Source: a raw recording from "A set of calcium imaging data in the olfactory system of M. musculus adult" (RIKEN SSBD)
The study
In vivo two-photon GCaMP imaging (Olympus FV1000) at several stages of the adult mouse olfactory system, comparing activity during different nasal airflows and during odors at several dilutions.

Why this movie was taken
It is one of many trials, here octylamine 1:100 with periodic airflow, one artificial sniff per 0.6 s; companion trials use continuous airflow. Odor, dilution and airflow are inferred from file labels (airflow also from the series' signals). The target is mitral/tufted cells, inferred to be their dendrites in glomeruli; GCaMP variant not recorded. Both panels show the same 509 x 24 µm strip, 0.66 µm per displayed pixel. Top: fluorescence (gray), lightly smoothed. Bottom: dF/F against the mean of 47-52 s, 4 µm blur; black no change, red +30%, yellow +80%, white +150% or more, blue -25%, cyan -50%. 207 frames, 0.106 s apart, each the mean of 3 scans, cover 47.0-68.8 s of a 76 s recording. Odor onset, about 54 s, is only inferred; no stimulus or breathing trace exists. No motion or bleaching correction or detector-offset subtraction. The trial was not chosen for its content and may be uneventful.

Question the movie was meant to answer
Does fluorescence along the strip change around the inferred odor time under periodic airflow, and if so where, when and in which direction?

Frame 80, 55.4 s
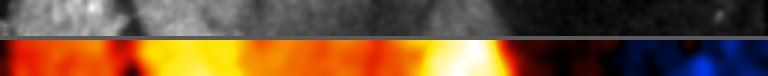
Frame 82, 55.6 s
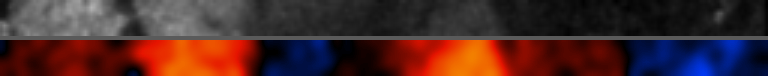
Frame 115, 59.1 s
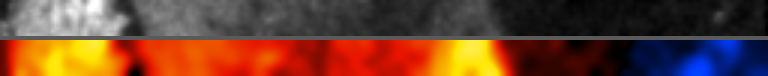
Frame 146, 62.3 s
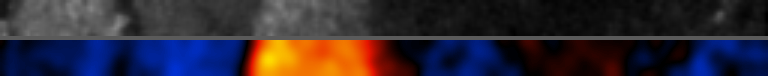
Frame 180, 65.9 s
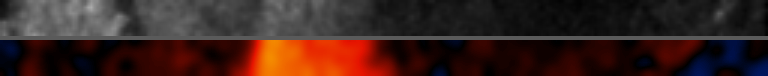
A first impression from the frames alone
A subglomerular hot patch appears during odor and persists in the post-odor sniff pulses, unlike the pre-odor airflow pattern. Seen: before odor, the farther glomerulus's rises and troughs are centred in its middle (47.5, 48.2, 51.4 and 53.8 s). From 56.3 s its strongest dF/F lies in a small patch near its border (56.3, 57.6, 59.4 and 60.0 s), and the patch stays strongest in the post-odor pulses at 61.3, 62.6, 63.2, 63.7 and 65.9 s. At 61.3 s the neighbour is about 29% below its mean, so mixing of the neighbour's light cannot raise the patch. By 67.5-68.8 s the trough is again centred in the middle. Inference: the enhanced sniff response has the odor-era spatial pattern, which could mean the same tufts or sensory axons are recruited (residual odor, or potentiation of odor-driven synapses), or that a different cell's tuft lies there. dF/F also depends on local resting fluorescence, and small pre-odor signals are noisier.

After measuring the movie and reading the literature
Strong sniff responses light a glomerulus's edges more
In one mouse olfactory glomerulus, filmed in two trials, air puffs before an odor raise the edges and centre about equally, while odor pulses and the enlarged puff responses after the odor raise the edges relatively more, a change that may simply follow how strong each pulse is.

A glomerulus gathers axons of one receptor type and the tufts of a few dozen sister output cells. Here one glomerulus pulses with each air puff before, during and after octylamine. Does its internal pattern change, and do post-odor puffs follow the odor's pattern?

The decisive test is missing: no pre-odor pulse is as large as any post-odor pulse, so odor history and pulse strength cannot be separated cleanly. There is also no stimulus trace, depth stack or labelled cell.

The observation itself holds. I recovered dF/F from the palette and absolute fluorescence from the gray panel, which agree linearly, and measured how much the edge rises per unit rise of the centre. Slopes for pre-odor, odor, early and late post-odor pulses are 0.96, 1.28, 1.21 and 1.08 here, and 0.91, 1.31, 1.17 and 1.05 in the only other periodic trial, using the same region. Post-odor pulses exceed the steepest pre-odor pulse in 12 of 13 and 10 of 12 cases. Early post-odor maps resemble odor maps (r 0.98, 0.96) more than pre-odor maps (0.88, 0.88), and the change map repeats across trials (0.92). It is a 20-35% reweighting of both edges against the centre, not one new patch, and starts with the first odor pulse.

The neighbouring glomerulus shows no such change beyond noise, so the count is one of two glomeruli, in one field.

Cause is untested. When pulse size is modelled, a pre-to-post step survives in the main movie (0.130±0.047) but not in the replicate (0.027±0.072), and a post-to-odor step survives in the replicate (0.111±0.022) but not in the main movie (-0.005±0.039). Source-dependent recruitment and strength-dependent recruitment are therefore about equally likely. If odor matters, residual odor is the simplest source; the equally odor-responsive third glomerulus, which shows no post-odor pulses, and the undershoot under continuous airflow count against a simple residue, without excluding it.

The neighbour's light is excluded for the first post-odor pulse, and sideways motion is below a pixel. An out-of-plane process or small axial shift remains possible. Averaging and smoothing blur the patch but act alike in all epochs.

Two-component glomeruli are known in Xenopus axons (PMC8270923) and microdomains in mouse axons (PMC6265328); sister-cell diversity is established. What is left as new is this before/during/after comparison in one mouse glomerulus. The source paper was not accessible.

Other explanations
Strength-dependent recruitment: about 40%, see (b); this is now a co-leading explanation, not a weakened rival.

Out-of-plane glomerulus or process, or a small axial shift: about 12%. Not testable in one plane. Fine detail at the strip ends stays similar pre to post (r 0.94-0.98), which argues against a large focus change; detail in the neighbouring glomerulus falls to 0.92 and 0.89, also in continuous trials (0.87, 0.85), so some change of focus or activity pattern is possible there.

Static indicator nonlinearity at the patch: about 5%. Within an epoch the relation is roughly linear, and at equal centre brightness epochs differ. Against me: late post-odor data curve upward mildly (quadratic 0.85, 0.76), and early post-odor rising frames in the matched range are too few to test.

Neighbour's light: under 3% for post pulses. At the first post-odor pulse the neighbour is 41-49% below baseline (black-level-subtracted) and does not follow (slope 0.01, -0.02), yet patch slopes are 1.18 and 1.15. During odor the two correlate about 0.9, so mixing then is not excluded.

Sideways motion: about 2%. Estimated shifts stay below 1 displayed pixel (0.66 um), with a known shift recovered.

Processing: each frame averages 3 scans (0.106 s, about 5.6 frames per sniff) and the panels are smoothed. This under-samples peaks and blurs the patch edge, so its width is not resolved, but it acts alike in all epochs and cannot make the epoch difference. The 47-52 s baseline division was bypassed. The excerpt (47.0-68.8 s) cuts off the end of recovery. Noise is excluded by split halves and the replicate.

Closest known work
Nearest: PMC8270923 (passages opened): in Xenopus larvae, sensory axons in single glomeruli typically show two sensitivity profiles, exposed by varying dose. Same: spatially distinct components within one glomerulus whose balance depends on drive. Differs: species, presynaptic, no airflow, no test after odor.
PMC6265328 (passages opened): mouse sensory-axon microdomains with distinct odor tuning, in about 4.8% of glomeruli in OMP+/- or wild-type-OMP mice. Differs: tuning across odors.
PMC6597857 (passages opened): artificial inhalation; sister tufted cells differ in dynamics; some superficial tufted cells respond to clean air; small transients after odor attributed to incomplete clearance. Differs: no maps within tufts across epochs.
PMC5890244 (passages opened): sister mitral/tufted cells differ by odor; not spatial.
PMC6175855 (passages opened): one glomerulus's neuropil treated as one signal.
PMC13116878 (passages opened): airflow-driven basal activity across glomeruli.
Left as new: only the before/during/after-odor reweighting of edge versus centre in one mouse mitral/tufted glomerulus.

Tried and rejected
Neighbour-partialled regression during odor is unstable (neighbour-centre r 0.7-0.9) and gives a top-bottom gradient in ratio maps; not relied on. Post-odor pulses look 60-75 ms later than pre-odor, but fitted frequency differs between epochs (about 1.67 vs 1.69 Hz), so not claimed; patch and centre are within 7 ms in phase. A size-overlap comparison of odor and post pulses (main 1.28 vs 1.21, p=0.05; Oca_8 1.31 vs 1.17, p=3e-4) had unequal mean sizes; the linear size model of a check supersedes it and removes the difference in the main movie. The neighbouring glomerulus as a second case was negative. Continuous-airflow quiet periods have signals too small to use. The first motion script failed and was replaced by a validated one.

